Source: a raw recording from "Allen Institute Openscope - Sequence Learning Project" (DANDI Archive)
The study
Head-fixed mice passively watch three 2 s greyscale natural movie clips (A, B, C) while two-photon microscopy images four visual cortical areas at two depths each. Sessions with clips and grey screen in random order come before and after training on the fixed sequence A-B-C.

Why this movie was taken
It is one of many recordings, not chosen for what it shows, from a random-order session with three earlier training sessions on record. Awake male mouse 684475, 109 days old (Cux2-CreERT2;Camk2a-tTA;Ai93); lateromedial visual cortex (LM), 170 µm deep, start of session. GCaMP6f in upper-layer excitatory neurons brightens when a cell fires. Left: fluorescence, fixed contrast. Right: dF/F against each pixel's median in this clip, 0% black to +25% white; flickering speckle is noise. 142 frames, 0-59.25 s, about 0.42 s apart, each averaging 4 raw frames; smoothed, motion-corrected by the authors, bleaching uncorrected. Pixel 1.18 µm. Running speed 0 throughout. Onsets (s): A 6.8, 10.8, 12.8, 16.8, 26.8, 30.8, 38.8, 56.9, 58.9; B 0.8, 4.8, 8.8, 20.8, 34.8, 40.8, 46.8; C 14.8, 24.8, 28.8, 42.8, 44.8, 54.9; grey -1.2, 2.8, 18.8, 22.8, 32.8, 36.8, 48.8, 50.8, 52.9.

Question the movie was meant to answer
Does fluorescence in this LM field change over the minute, where, and does any change relate to the clips or grey screen?

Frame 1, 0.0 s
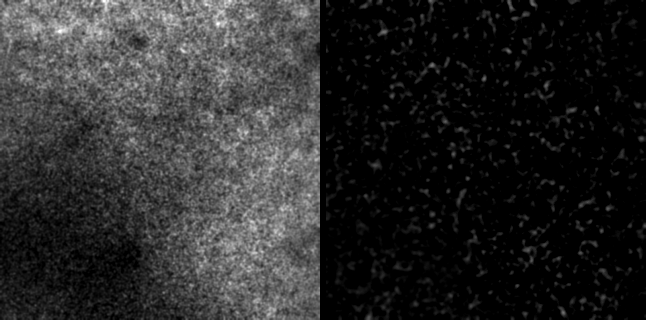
This field lies in layer 2/3 of LM, a higher visual area that, from other work, gets strong input from V1 and exchanges signals with other visual areas and thalamus. Its excitatory neurons carry GCaMP6f: when a cell spikes, calcium enters through voltage-gated channels, binds the sensor and brightens it within tens to hundreds of milliseconds, then fades as calcium is pumped out. Dendrites and axons between the somata carry the sensor too, so the tissue can glow diffusely when many processes are active together. Upper-layer cells usually fire sparsely, so a clip might engage only a few neurons, or shift the whole neuropil through common input or arousal.

The mouse is still and has viewed grey screen for 1.2 s; clip B begins at 0.8 s. Sensor-bearing tissue forms a grainy haze with few separable cell bodies, probably mostly neuropil. The small dark spot is probably a vessel in cross-section, and the broad dim zone is probably shadowed by a surface vessel, so dimness there need not mean inactive neurons. The dF/F shows only scattered noise-like flecks, with no cell-sized or field-wide rise. The network thus shows no detectable calcium increase above its typical level for the minute, though weak or isolated spiking could be missed.

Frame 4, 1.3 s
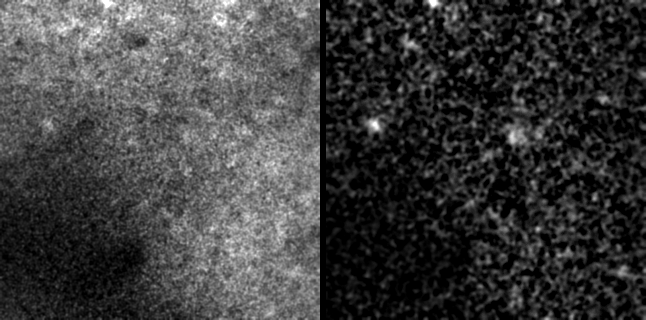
LM's upper-layer network becomes more active around the start of clip B, first in one spot and then across the tissue. A cell-sized site beside the shadowed zone brightens at about 0.8 s and stays bright at 1.3 s. By then a broader patch near mid-field, a spot at the field's edge and a few weaker sites have joined it, and the surrounding neuropil has risen modestly. The compact site is probably a soma firing a burst, with calcium entering faster than it is cleared. The diffuse rise probably sums small calcium increases in many dendrites and axons.

A shared visual drive, relayed largely through V1, could explain this timing, but so could arousal or spontaneous activity coinciding with the switch from grey. The first site is bright so close to onset that, with averaged frames, it may have fired before the clip. A slight focal shift could add to the diffuse rise. One onset cannot decide; repeats of B will test it.

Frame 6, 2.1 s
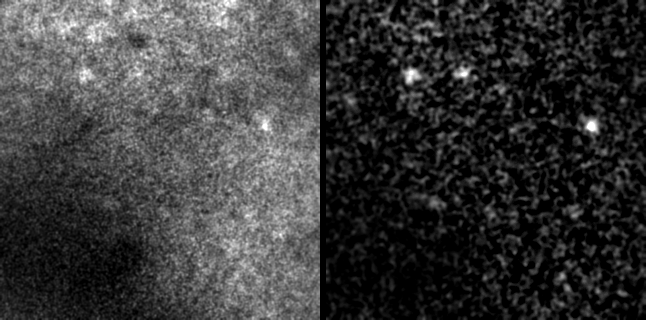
LM's activity passes from one small set of neurons to another while clip B is still playing. The site beside the shadowed zone is only weakly bright at 1.7 s and lost in the noise by 2.1 s, while the broader mid-field patch lasts through 1.7 s and then disappears. Such fades within a frame or two suggest that firing slowed and calcium was pumped out, as expected for a fast sensor like GCaMP6f. A site across the field begins to rise at 1.7 s and is compact and strong by 2.1 s, when two more cell-sized sites appear below the small presumed vessel. These are probably somata firing bursts.

The diffuse neuropil signal has also eased, so these late sites stand out from their surroundings and are not just part of a shared rise. Different neurons may prefer different moments of the clip, as seen in other visual cortex recordings, but unrelated spontaneous bursts would look the same in one showing.

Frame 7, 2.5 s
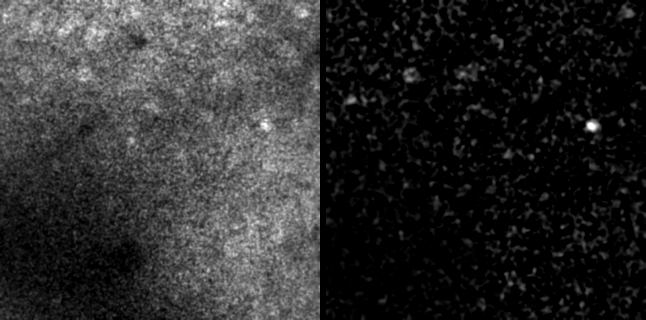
LM's activity narrows to essentially one strongly active neuron while clip B is in its last moments. The two sites near the small presumed vessel, bright at 2.1 s, have lost most of their signal by 2.5 s, so their bursts were probably brief, with calcium clearance now outpacing entry. The fading site farther from the vessel has a ring-like outline, which would fit a soma whose nucleus excludes GCaMP6f and supports calling it a cell body, though noise could shape so weak a signal. The cell across the field stays almost as bright. Because GCaMP6f would normally fade noticeably in 0.4 s, that cell probably kept spiking after the others slowed.

The neuropil has dimmed further, suggesting that less shared input is reaching dendrites and axons, although a small focal shift could contribute. The clip has not yet ended, so its offset cannot explain this decline; changing movie content or waning arousal could.

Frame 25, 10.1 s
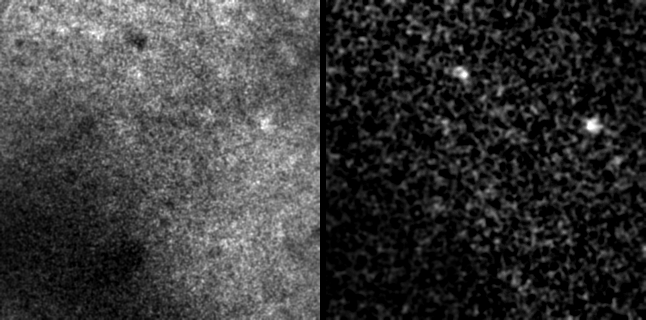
LM's neurons begin to show a link to the clips: the cell across the field has now become active late in all three showings of B. It is strong at 6.3 and 10.1 s, about 1.3-1.5 s into the clip, matching its 2.1-2.5 s signal, and is undetectable in mid-grey, early in B and during A, so a feature at that moment of B probably drives it. B's opening also recruits its early pattern again: the site beside the shadowed zone returns at 5.0 and 9.2 s, 0.2-0.4 s into B, with the broad mid-field patch. A site below the presumed vessel, active late in the first B, is strong again at 10.1 s but weak at most at 6.3 s.

A engages a separate group. A cell on the far side of the vessel brightens at 7.6 s, and by 8.0 s, 1.2 s into A, a neighbouring pair below mid-field and a cell beside the vessel burst together; one of the pair is the strongest signal so far and shows a process, probably a dendrite. One A cannot establish a link. A cell at the field's edge is active from late B through A, so it does not follow one clip. Grey at 3.8 s is quiet. Neuropil rises modestly at 6.3 s and more at 10.1 s, perhaps from shared input or arousal.

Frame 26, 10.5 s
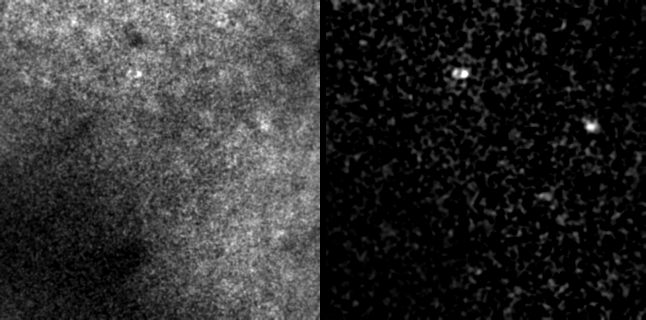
LM's shared activity subsides while two neurons stay active, 1.7 s into the third B and before the clip ends. Between 10.1 and 10.5 s the diffuse neuropil signal drops across the field, probably because fewer dendrites and axons are being driven. It also dimmed at this point in the first B, which fits a change in movie content, although waning arousal or a small focal shift remains possible.

The cell across the field is only slightly weaker, so it probably kept firing. The site below the small presumed vessel is at least as strong and now has two bright lobes around a dimmer centre. That fits a soma whose nucleus excludes GCaMP6f, though two touching cells could look similar. In the first B this site had largely faded by the equivalent moment, so its response varies in duration as well as reliability. A faint site lower in the field is too weak to call a response.

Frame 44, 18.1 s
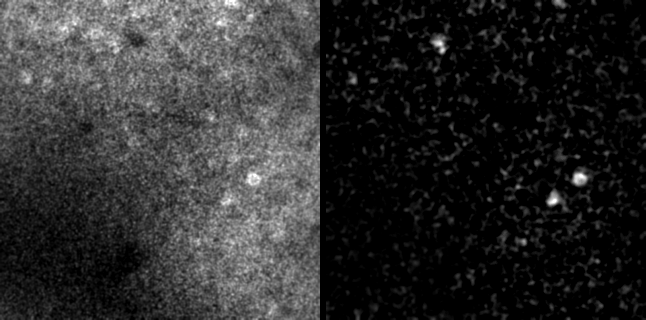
LM's upper layer now shows A-linked neurons that recur in consistent order. In each of the three latest As, a cell near the edge beyond the presumed vessel fires at about 0.8-1.1 s, and one member of the neighbouring pair below mid-field rises at 1.0-1.3 s, together with the cell beside the vessel. The partner follows: undetectable at 1.0 s (11.8 s), equal at 1.3 s (18.1 s) and dominant by 1.4-1.5 s (12.2 and 14.3 s). These are the positions active in the first A, so all four showings have now engaged the group. Successive features of A probably drive it, since unrelated bursts would rarely keep this order. The first pair member shows a dim centre, fitting a soma with a sensor-free nucleus.

A cell at the field's edge stays bright across two back-to-back As and into C, suggesting continued spiking that does not follow one clip. C brings two others: a cell near that edge at 15.5 s, 0.7 s in, and a cell inside the shadowed zone that peaks at 16.4 s, 1.6 s in, and is still fading as A begins, so neurons there can fire strongly. One C showing cannot establish a link.

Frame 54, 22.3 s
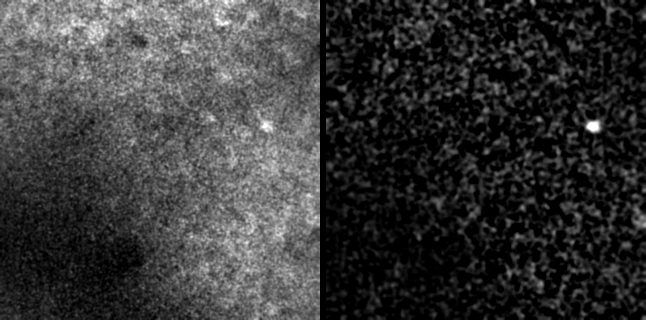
LM's late-B neuron responds again, making four showings out of four. The same cell across the field is undetectable during grey and early B but intensely bright at 22.3 s, 1.5 s into the clip. That recurrence strengthens the case that a particular moment of B drives it; rising at clip onset or arousal alone would not explain such consistent timing. The site below the presumed vessel is undetectable here, again less reliable.

The A-active sites are lost by 18.9 s, so their firing probably stopped around the clip's end and calcium was cleared. Grey is mostly quiet, but the site beside the shadowed zone flashes at 19.3-19.7 s, 0.5-0.9 s into grey. The same site then returns at 21.4 s, 0.6 s into B, with the mid-field patch, as it has early in every B so far. It has stayed dark in A and C, so it is linked to B's opening but is not strictly selective, because it also fired here with no clip on screen. Neuropil rises modestly at 21.4 and 22.3 s, during B as in the earlier showings, which favours shared visual input over a chance change in arousal.

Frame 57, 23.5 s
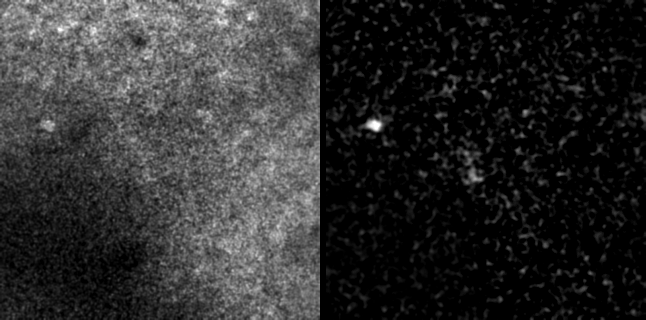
LM's late-B neuron falls silent as the clip ends, and a different, smaller set takes over in grey. The late-B cell has already faded sharply by 22.7 s, just before grey begins at 22.8 s, and is undetectable by 23.1 s. Its firing therefore probably slowed as the movie content changed rather than because the clip switched off. Neuropil dims too, fitting less shared drive.

The cell beside the shadowed zone is weak at 23.1 s and strong by 23.5 s, 0.7 s into grey. It is the same site that flashed 0.5 s into the last grey and early in each B. It did not fire at the onsets of A or C, nor after the first clip-to-grey change, so a switch between stimuli cannot be enough to drive it; clip offset on some occasions, or spontaneous bursting, remains possible. The faint patch active with it lies about 65 µm from the patch seen early in B, so this is not a full repeat of that pattern. A site at the field's edge also lights up at 23.1 s and is gone by 23.5 s, too brief to link to grey.

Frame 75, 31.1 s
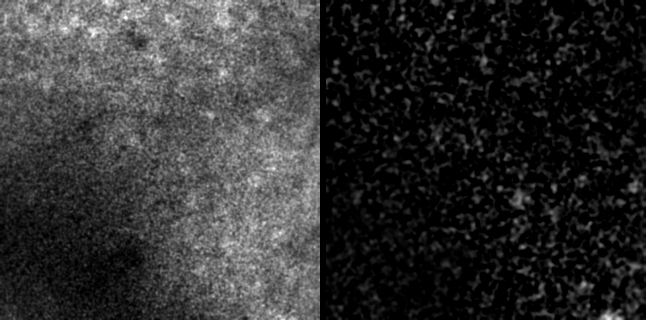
LM now shows a neuron that recurs with clip C. A compact cell inside the shadowed zone is clear at 26.1-26.5 s, 1.3-1.7 s into C, fades as A starts, is undetectable later in that A (27.3 and 28.6 s), and returns at the same position from 29.8 s, peaking at 30.3 s, 1.5 s into the next C. It fired at the same phase of the first C, so three showings of three support drive by a feature late in C. A cell near the field's edge also responds about 0.4-0.8 s into both Cs, as it did in the first.

The A group returns between them. The first member of the pair below mid-field is strong from 27.7 s and ring-shaped at 28.6 s, as expected for a soma with a sensor-free nucleus; the cells beside the presumed vessel and near the opposite edge join it, but the partner stays silent, so it responds less reliably. Neuropil is low at 28.6 s, so shared drive need not explain the cell's signal.

The site active in grey at 23.5 s is gone by 24.8 s and silent through these clips, as in earlier As and Cs. At 31.1 s an edge site brightens early in A.

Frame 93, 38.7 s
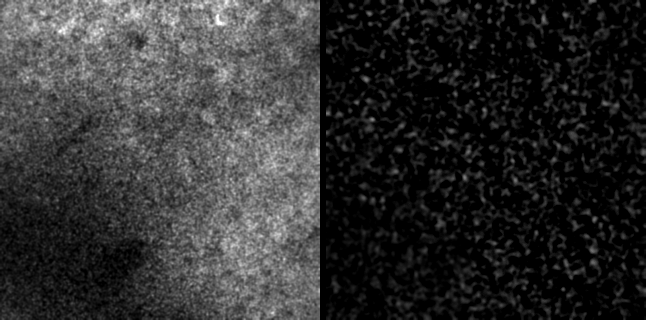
LM's neurons again split by clip. In A, the first member of the neighbouring pair and the cell beside the presumed vessel burst at 31.9 s, 1.1 s in, and the partner overtakes at 32.4 s, repeating the earlier order. Neuropil is low at 32.4 s, so these are probably bursts in individual neurons rather than shared drive. By 33.6 s, 0.8 s into grey, all three are undetectable, but grey is not silent: the site beside the shadowed zone shows a weak flash then, and a cell above mid-field becomes strong at 34.5 s, 1.7 s into grey, and is lost at B's onset. That burst has no visual event to explain it and is probably spontaneous.

B replays its own order. The site beside the shadowed zone and the mid-field patch are active at 35.3 s, 0.5 s in. The late-B neuron follows at 36.1-36.6 s, making five showings out of five, although weaker this time, and a site below the vessel, active late in two earlier Bs, is very strong at 36.6 s. These are lost in grey by 37.4 s. The next grey shows no strong site, so the shadowed-zone site's grey firing remains occasional while its early-B firing is regular.

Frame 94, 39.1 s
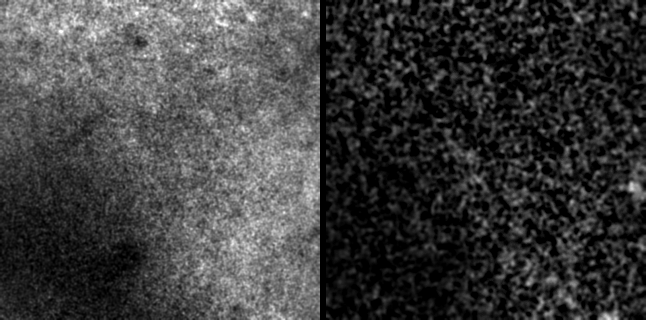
LM's upper layer leaves the quiet of grey as clip A begins, with local sites activating and the neuropil rising around them. At 38.7 s, just before the 38.8 s onset, no cell-sized signal is detectable. By 39.1 s, 0.3 s into A, a compact site at the field's edge is bright, a second lies along the adjoining edge, and the diffuse signal has risen by nearly 3%, one of the two largest rises so far. The compact sites are probably somata or thick dendrites in which spiking has let calcium in. The broader rise probably sums weaker signals in many dendrites and axons.

The delay suits visual input plus GCaMP6f's rise time. The first edge site also brightened 0.3 s into the previous A, and more weakly at the start of earlier ones, but not at the onsets of B, C or grey. The two preceding As followed C, so a change from grey is not required and an early feature of A probably drives it. Arousal could contribute to the diffuse rise, which is larger here than in earlier As. The A pair below mid-field is not yet distinct, consistent with its later responses.

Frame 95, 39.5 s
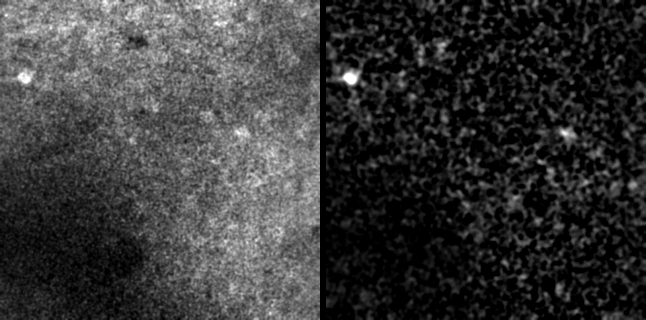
LM's activity passes from the onset-active edge sites to a different pair of neurons as clip A proceeds. By 39.5 s, 0.7 s into A, one cell near the edge beyond the presumed vessel has gone from undetectable to the strongest signal in the field within a single frame step, bright even in raw fluorescence. Thin extensions from its compact body, one reaching the field's edge, are probably proximal dendrites filling with calcium during a burst of spikes. A second, weaker cell-sized site appears across the field.

The strong cell sits where a cell has brightened about 0.7-1.1 s into every earlier A and at no other time, so this is probably the same neuron driven by an early-middle feature of A; spontaneous bursting would not keep that timing over seven showings. It opens the A sequence, ahead of the pair below mid-field, which is not yet detectable. The onset edge sites have nearly faded and nearby neuropil has dimmed, suggesting their drive was brief.

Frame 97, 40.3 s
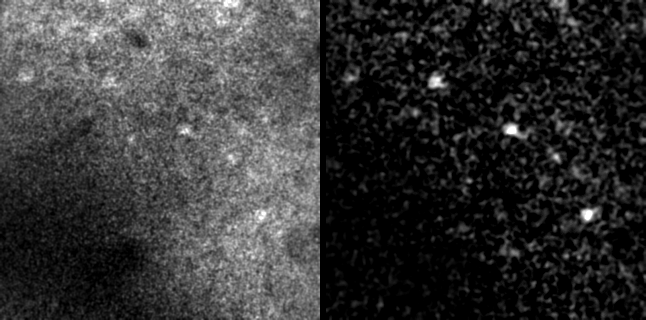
LM's upper layer hands activity from the edge neuron to the rest of the A group and then to a new set of cells late in the clip. That neuron is still strong at 39.9 s, so it probably kept firing, but by 40.3 s, 1.5 s into A, only a weak signal remains, as expected once spiking slows and calcium clearance wins. At 39.9 s, 1.1 s into A, the first member of the pair below mid-field and the cell beside the presumed vessel are active at their usual phase, but weaker than before and brief; the partner does not follow. The group therefore still responds, with lower gain.

Between those two frames, a mid-field cell, one lower across the field and one below the presumed vessel become bright, with a fainter site between the first two. A short extension from the mid-field cell may be a proximal dendrite. Neuropil dims meanwhile, so shared drive is an unlikely cause of these rises. The site below the vessel lies about 30 µm from each of the two that fired late in B, so it is probably another neuron and says nothing about their selectivity. These late cells were not part of the earlier As, so one showing cannot link them to A.

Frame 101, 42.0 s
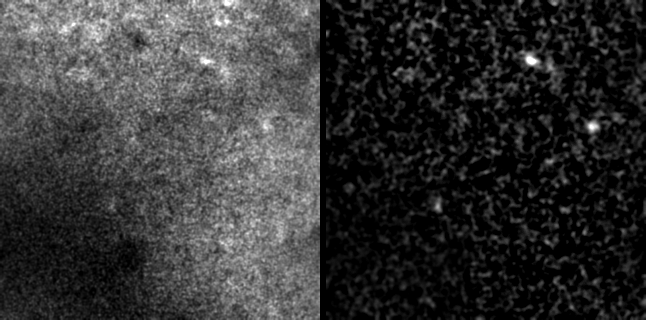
LM's upper layer exchanges its late-A cells for B's neurons as clip B replaces A. By 40.8 s the cell below the presumed vessel is undetectable and the mid-field cell has nearly faded. The lower cell stays bright but is lost by 41.2 s. Their spiking probably slowed around the clip's end, letting calcium clearance win.

B then replays its order for a sixth time. The compact site beside the shadowed zone flashes 0.4 s into B and is weak by 41.6 s, when the broad mid-field patch is visible. Both match the positions active early in previous Bs, so an early feature of B probably drives them, although the compact site has also flashed in grey. A cell at the field's edge strengthens through 41.6 s, then largely fades; it has been active in A, B and C.

By 42.0 s, 1.2 s into B, two other compact sites jump from undetectable to strong. Both are probably bursting somata, and the one across the field is the late-B neuron, now active in six showings of six. Neuropil peaks near 41.6 s, as it does in the middle of other Bs, and is falling when these cells rise, so shared drive alone would not explain such local signals.

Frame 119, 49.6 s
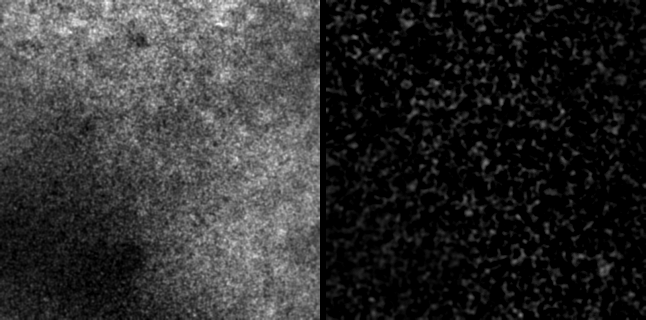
LM's upper layer quiets after B, responds late in the second of two Cs, and then fires a different set in the next B. The late-B neuron is at its strongest at 42.4 s and gone by 42.9 s, as B gives way to C. Apart from edge sites at 42.9 s, the first C is almost silent, so the C cell in the shadowed zone misses this showing. It does fire in the second, clear at 46.2-46.6 s, 1.4-1.8 s in and undetectable at 1.0 s, which is its usual phase.

In B, at 47.1-47.5 s, a compact cell on the far side of the shadowed zone is intense. It lies almost 200 µm from the early-B site, which stays dark for the first time in seven showings, so an early moment of B seems to have recruited another neuron. A second cell across the field is bright at 47.5 s, and a cell bordering the presumed vessel at 48.3 s; both are at new positions. The late-B neuron shows no clear rise in any frame of this B, its first failure. B's usual cells thus dropped out together, perhaps because arousal, gaze or adaptation changed the drive. By 49.6 s, 0.8 s into grey, no cell stands out.

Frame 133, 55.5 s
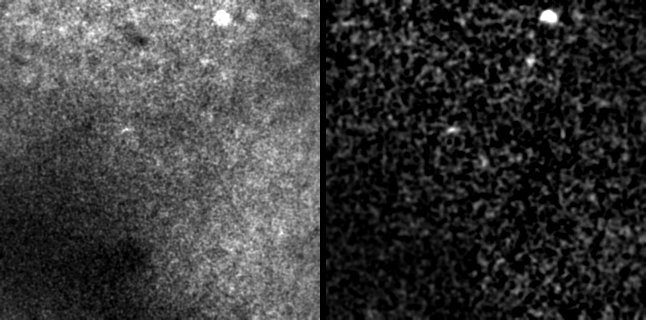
LM's upper layer fires on its own during about 6 s of unbroken grey, and one set of sites does so repeatedly. At 51.3 s a crescent-shaped site near the shadowed zone, a smaller companion about 60 µm away and two sites at the field's edges are active together; the crescent and companion return at 52.9 s and again, brightest, at 55.0 s. The screen stayed grey through the first two events, and the third had begun by 54.6 s, before C, so this is probably a spontaneous or arousal-linked ensemble rather than a visual response. The crescent may be the rim of a soma or a stretch of dendrite. It lies almost 90 µm from the early-B site, which stays dark throughout, so this is not B's pattern replayed.

A cell near the field's edge is bright at 54.6 s, 0.3 s before C, and fading by 55.5 s. A second cell, about 30 µm from it, is dark until 55.5 s, 0.6 s into C, when it becomes intense even in raw fluorescence. It is the cell that fired at this phase of three earlier Cs, so C's early content probably drives it. Neuropil also rises across the field; visual input fits this timing, though arousal could contribute.

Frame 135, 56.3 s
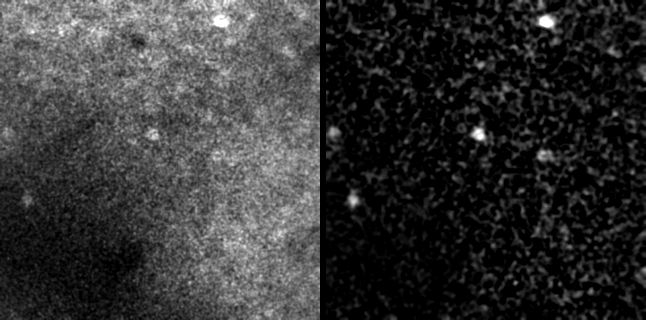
LM's upper layer switches from C's early activity to a larger group of single neurons in mid-clip, with a lull between. By 55.9 s, 1.0 s into C, the edge cell's strong signal, the crescent-shaped site near the shadowed zone and much of the neuropil rise have gone. The edge cell still shows a faint ring outline in raw fluorescence, so it probably stayed in focus while firing stopped and calcium cleared.

By 56.3 s, five sites have risen while neuropil stays well below its 55.5 s level, so they are probably somata bursting individually. The edge site is now ring-shaped and centred about 6 µm from its earlier position, while other cells have not moved, so it is probably a touching neighbour. The site in mid-field is separate from the one just lost. The site in the shadowed zone is the C-linked cell, returning 1.4 s into the clip; it has now fired in five of six Cs, always after about 1.2 s, which supports drive by a late feature of C. The lull before it fits that delay: early and late C content appear to engage different neurons.

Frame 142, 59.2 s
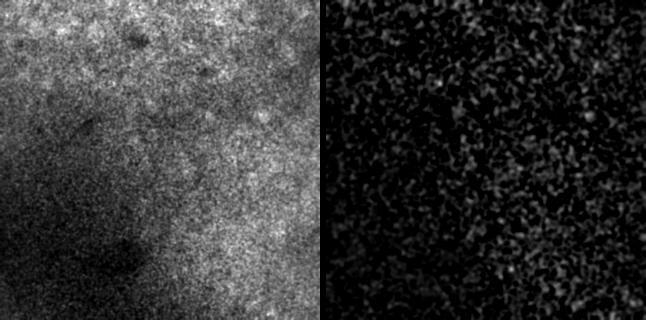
LM's upper layer ends the minute by relaying activity through a few cells at a time during A, then falling nearly quiet as A repeats. The C-active cells fade through 56.7 s and are lost by 57.1 s, so their spiking probably slowed and calcium was cleared. At 57.1 s, 0.2 s into A, a compact cell below the shadowed zone's edge is intense; drive from A's opening or a burst begun earlier could explain it.

The A sequence then runs for the eighth time, weakly. The edge cell beyond the presumed vessel brightens at 57.6 s, 0.7 s in; the first member of the A pair, here two-lobed, and the cell beside the vessel follow at 58.0 s, 1.1 s in. The partner stays silent, as in the previous A. At 58.4 s, 1.5 s in, the sites below the vessel and in mid-field that fired at this phase of the previous A return, with one other, so they may belong to the late part of the sequence. Another mid-field cell follows at 58.8 s. Neuropil is low at 58.4 s, favouring individual bursts.

The edge site that had marked A's onset is faint at best in both of these As, so its response has weakened. Overall, activity is sparse and brief, with the same cells recurring at the same phase of a clip but with variable strength.

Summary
In LM's upper layer, visual and internal inputs drive spikes, calcium enters, and GCaMP6f brightens and then fades as calcium is cleared. Over the minute activity was sparse: a few probable somata were bright for one to three frames, then others replaced them. The same cells kept returning at the same phase of a clip. In A, a cell near the edge fired first (about 0.7-1.1 s), then one member of a neighbouring pair and a cell beside the presumed vessel (from about 1.0 s), then the pair's partner (about 1.4-1.6 s), as at 7.6-8.4, 11.8-12.2, 13.9-14.3, 17.6-18.1 and 31.9-32.4 s, and more weakly at 39.5-39.9 and 57.6-58.0 s. In B, a site beside the shadowed zone and a mid-field patch came early, and a cell across the field late (2.1-2.5, 6.3, 10.1-10.5, 22.3, 36.1-36.6, 42.0-42.4 s). In C, a cell near the edge fired at about 0.4-0.8 s and a cell in the shadowed zone at 1.2-1.8 s (16.4, 26.5, 30.3, 46.2, 56.3 s). Grey was mostly quiet, with bursts at 19.3, 23.5, 34.5, 51.3 and 52.9 s. The minute ended nearly quiet (59.2 s).

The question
Yes. Fluorescence changes, and much of the change follows the clips. The links are clearest in single cells. Two A cells, the edge cell and the first pair member, fired in all eight full showings of A; the vessel cell was clear in seven and weak in the eighth, and the partner fired in five. The late-B cell fired in six of seven Bs and the shadowed-zone cell in five of six Cs. None of these showed a comparable response to other clips or grey, apart from signal fading into the next stimulus. Shuffling the stimulus labels almost never reproduced such selectivity. A recording of the same field a day earlier shows the same cells firing at the same phases (edge cell and first pair member in all five As, late-B cell in six of eight Bs, shadowed-zone cell in five of six Cs). The early-B site is less selective: it fired in six of seven Bs but also in three grey periods. Neuropil also varied, by about 1% around its median with peaks near 3%. It was highest during B, peaking in every showing about 0.5-1.5 s in, and lowest in grey. No site responded consistently to grey. The tissue did not drift by as much as one pixel, and its structure looked the same when neuropil was high or low, so focus is an unlikely cause of these patterns, though pupil and gaze are not shown.

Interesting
First, each clip runs a short relay of neurons, such as edge cell, then first pair member, then partner in A. The relay kept its order when responses weakened, and the partner dropped out of the weakest showings. Cells may each encode a brief visual feature, with timing fixed and gain variable; in V1, responses to a repeated movie are likewise episodes stable in time but not in gain over weeks [PMC8397750]. I am fairly confident. Reversing or cutting the clips should move each response with its feature.

Second, a crescent-shaped site and its companion fired together three times around unbroken grey (51.3, 52.9, 55.0 s) and together in grey a day earlier, but did not recur with any clip. This could be a spontaneous ensemble; coactive groups that last weeks are known in visual cortex [PMC8376248]. Confidence is low to moderate, because the two could be parts of one cell or follow arousal. Longer grey recordings with pupil size, compared with shuffled data, would test it.

Third, neuropil favoured B, yet A's strongest bursts came when neuropil was low (28.6, 32.4 s). Shared input and local spiking may be partly separate; in V1, neuropil responses are more reliable than those of neighbouring cells [PMC5519560]. Confidence is low to moderate. Labelling incoming axons and local somata with separate sensors would test it.

